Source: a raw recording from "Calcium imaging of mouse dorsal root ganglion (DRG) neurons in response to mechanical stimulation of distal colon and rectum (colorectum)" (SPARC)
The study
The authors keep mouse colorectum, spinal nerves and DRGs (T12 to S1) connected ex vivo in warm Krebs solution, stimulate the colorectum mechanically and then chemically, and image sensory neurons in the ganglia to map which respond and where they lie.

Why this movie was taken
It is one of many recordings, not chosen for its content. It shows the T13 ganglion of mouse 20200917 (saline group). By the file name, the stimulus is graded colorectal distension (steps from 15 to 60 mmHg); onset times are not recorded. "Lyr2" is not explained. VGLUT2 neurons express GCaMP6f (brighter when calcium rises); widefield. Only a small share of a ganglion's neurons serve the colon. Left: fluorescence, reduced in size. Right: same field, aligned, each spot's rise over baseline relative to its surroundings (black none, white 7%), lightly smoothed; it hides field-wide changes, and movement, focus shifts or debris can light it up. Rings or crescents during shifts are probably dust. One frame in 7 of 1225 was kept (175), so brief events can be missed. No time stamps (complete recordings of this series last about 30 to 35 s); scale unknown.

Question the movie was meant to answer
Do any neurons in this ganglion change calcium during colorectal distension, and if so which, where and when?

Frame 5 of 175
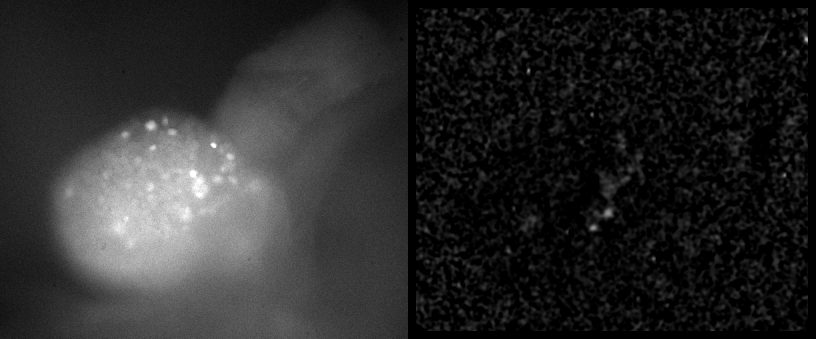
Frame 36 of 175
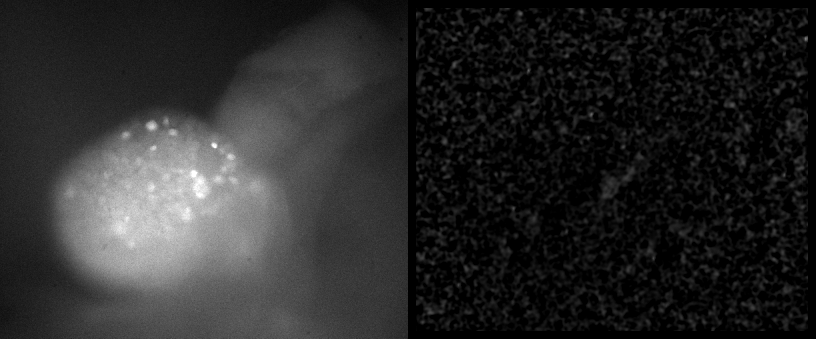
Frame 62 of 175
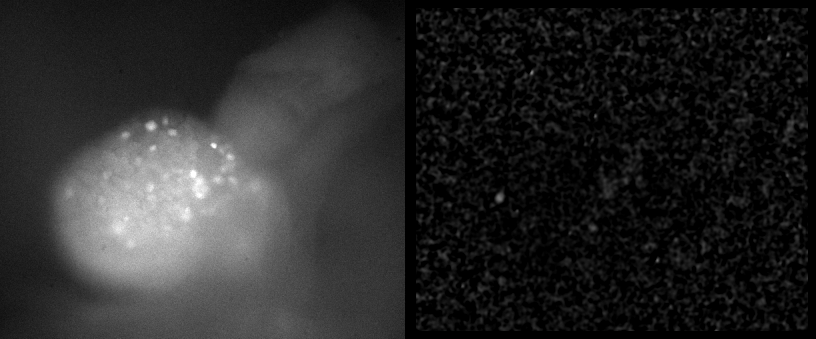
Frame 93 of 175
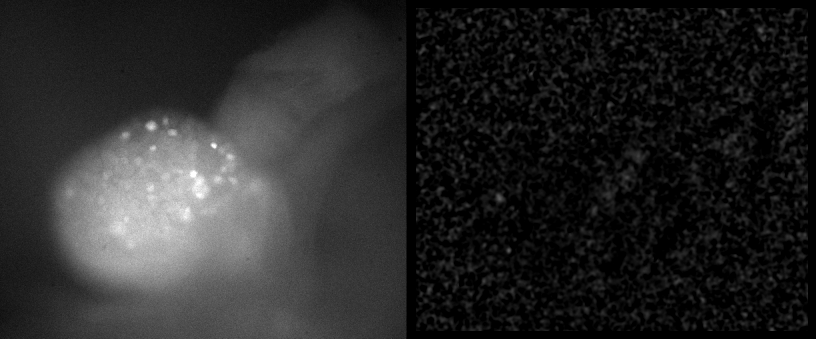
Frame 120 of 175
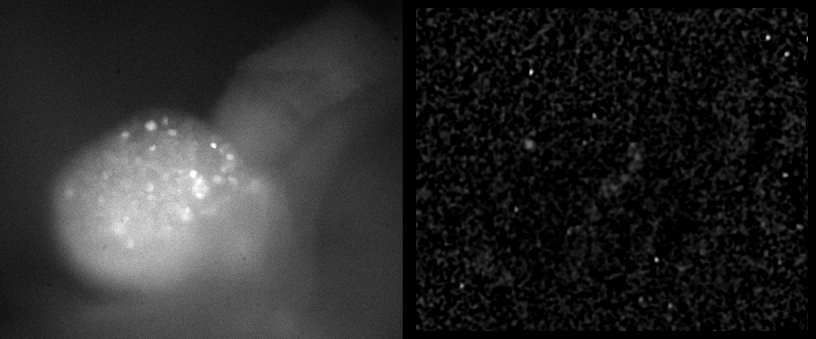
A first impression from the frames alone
The responder weakens and falls silent as the ganglion's displacement seems to grow. Frames: the neuron gives long calcium plateaus in displacements 1 and 2, two short bursts in the third, and nothing in the fourth. The aligned field's edge appears to shift slightly further at later displacements, and the stationary dust points stand out most in the fourth, which suggests the fourth was the largest shift. Inference: if displacement tracks pressure, the tissue carries its own record of a rising stimulus, and this afferent's output runs opposite to it. Known biology: graded stretch usually recruits more spikes, but adaptation, depolarisation block, receptor-potential fatigue or unloading of the ending by a contracting or fully stretched wall can reduce them. Loss of focus at the largest shift is the main technical rival. The Lyr1 recording, where the same cell answered the fourth displacement only briefly, makes chance silence less likely.

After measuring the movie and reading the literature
Gut-sensing neuron goes quiet at strongest stretch
In two recordings of one mouse ganglion, one nerve cell that was active during the first three inflations of the colon gave nothing (first recording) or one late burst (second) to the fourth, which moved the tissue most; because the biggest inflation came last, tiring and silencing by strong stretch cannot be told apart.

What cannot be tested comes first: the largest displacement was also the last, with no pressure record, so order and strength are confounded. Locking of this cell to the steps is itself only borderline (p=0.053 and 0.042).

One neuron on the side of this T13 ganglion away from the nerve is quiet before the first distension. In the main movie its mean rise over the four steps is 4.9, 6.3, 2.4 and 0.2%, against scatter of 0.3-0.4% at other spots. The silence in step 4 is not blur: 22 neighbouring spots keep their contrast, and no displaced response lies nearby. Keeping one frame in seven should not hide a sustained response.

The displacement half of the claim is wrong as worded. From the edge of the aligned image and, independently, from dust fixed to the camera, the ganglion moves about 2.0, 2.75, 1.5 and 4.75 display pixels. The fourth is largest, the third smallest, in 2 of 2 recordings. Over steps 1-3 of the main movie the cell's output goes with displacement, not against it.

What stands is a single break: weakening at the largest step in 2 of 2 recordings of this cell, complete in 1 of 2. Lyr1 gives 6.2, 8.7, 7.9 and 2.2%. There the cell does not fade by step 3, is active through the gap before step 4, and gives one late burst. The paper records two planes at once, so I checked whether Lyr1 and Lyr2 are one event: the cell's traces diverge (r=0.36 from step 3), so separate trials are likely, not proven. Three other distension movies offered no clear responder, so nothing extends beyond one cell in one mouse.

The cause is untested. I favour run-down over closely spaced steps, at about 45%, because splanchnic colonic afferents are known to adapt faster than pelvic ones to maintained distension. Lyr1's abrupt loss speaks against simple run-down and for silencing by strong stretch (about 20%). Waxing and waning bursts only loosely tied to the stimulus are as likely (about 20%): one of six onset rises precedes the movement, and Lyr1 fires through a gap.

The nearest paper opened, PMC7991386, already plots image shift during distension by caption, and sorts cells into classes in which one that answers the lowest pressure answers all higher ones. Left as new is one cell that, in one of two recordings, does not fit. Its authors caution that GCaMP amplitude is a poor measure of firing. This is a reason to try random or descending steps with rest, not a new class.

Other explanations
1. Silencing by the largest stretch (unloading of the ending, conduction or depolarisation block): about 20%. For: abrupt loss in Lyr1; no onset rise at step 4 in 2 of 2. Against: size and order fully confounded; Lyr1 still bursts during step 4; no test of mechanism here.
2. Bursting that waxes and wanes, only loosely tied to the steps: about 20% (raised after). For: locking p=0.053 and 0.042; Lyr1 rises one frame before step 2 and is active through gap 3. Against: quiet before step 1 and at the end in both, rises within 1-2 frames in 5 of 6 onsets.
3. Stimulus delivery or wall state (contraction, leak, cannula shift) so that this ending was not loaded: about 12%. For: step 3 moves the ganglion less than step 2 in 2 of 2, so displacement is not a clean pressure gauge. Against: same displacement pattern in both recordings.
4. Focus, misalignment or dust: about 3%. Neighbour contrast unchanged, no displaced response. The spot at (248,259) that lights up in step 4 of both recordings is probably dust and is not counted as a cell.
5. Lyr1 and Lyr2 as one event at two focal planes. The paper records two planes simultaneously, so I tested it: displacement traces match (r=0.98), as any programmed stimulus would, but the cell's traces correlate only 0.51 before and 0.36 after step 3 begins, and gap 3 reads 8.79% against 0.95%. One cell seen twice should give scaled copies. Separate trials are likely, not proven; if wrong, the two recordings are not independent.

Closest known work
Nearest: PMC7991386 (opened): same rig, stimulus and published shift trace; no loss-at-top-pressure class in the text. Left as new: one cell in two recordings that weakens at the largest, last step, with movement measured alongside.
PMC6288476 (review, opened in passages): faster adaptation of splanchnic muscular afferents, rapid adaptation of many mesenteric ones; concerns maintained distension, not loss across rising steps.
PMC6513768 (opened in passages): L5-S1 ganglia, same classes; no such class in the passages read.
PMC6971316 (opened in passages): whole splanchnic nerve response to phasic distension peaks then falls to a lower sustained level; three distensions given first to reach a stable response; equal pressures.
PMC13254814 (preprint, opened in passages): bladder afferents whose firing plateaus, and a rare constitutively firing class inhibited by noxious stimuli, not studied further; different organ, and cell A is quiet before step 1.
PMC4983623 and PMC3791392 (opened in passages): nothing closer found.
PMC2838514: not in the open collection, not read.

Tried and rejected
Direct registration of the left panel showed only sub-pixel residuals because that panel is already aligned; displacement came from its edge and from dust. First dust script failed, replaced in a check. Rejected: steadily growing displacement; focus loss. Not used: spots (199,213) and (185,227), bright at the start and decaying, the second with a burst near frame 54. The spot (120,143) brightens in step 4 of the main movie only (1.5% mean, up to about 5%), not in Lyr1, so recruitment at the top step is unproven. Search for other cells losing step 4: none clear in 5 movies.
PROCESSING. Keeping 1 frame in 7 can miss brief events, but the paper puts a single-spike transient near 1.3 s, about 6 kept frames at 35 s per movie (inference), so sampling alone should not hide a sustained response over 23 frames; a small single-spike response could fall under the noise (0.8% per frame, widefield background). The right panel's smoothing and baseline were avoided by measuring the left panel. Eight-bit saturation did not reach the cell (maximum 181 and 201). The 1225 raw frames were not available.

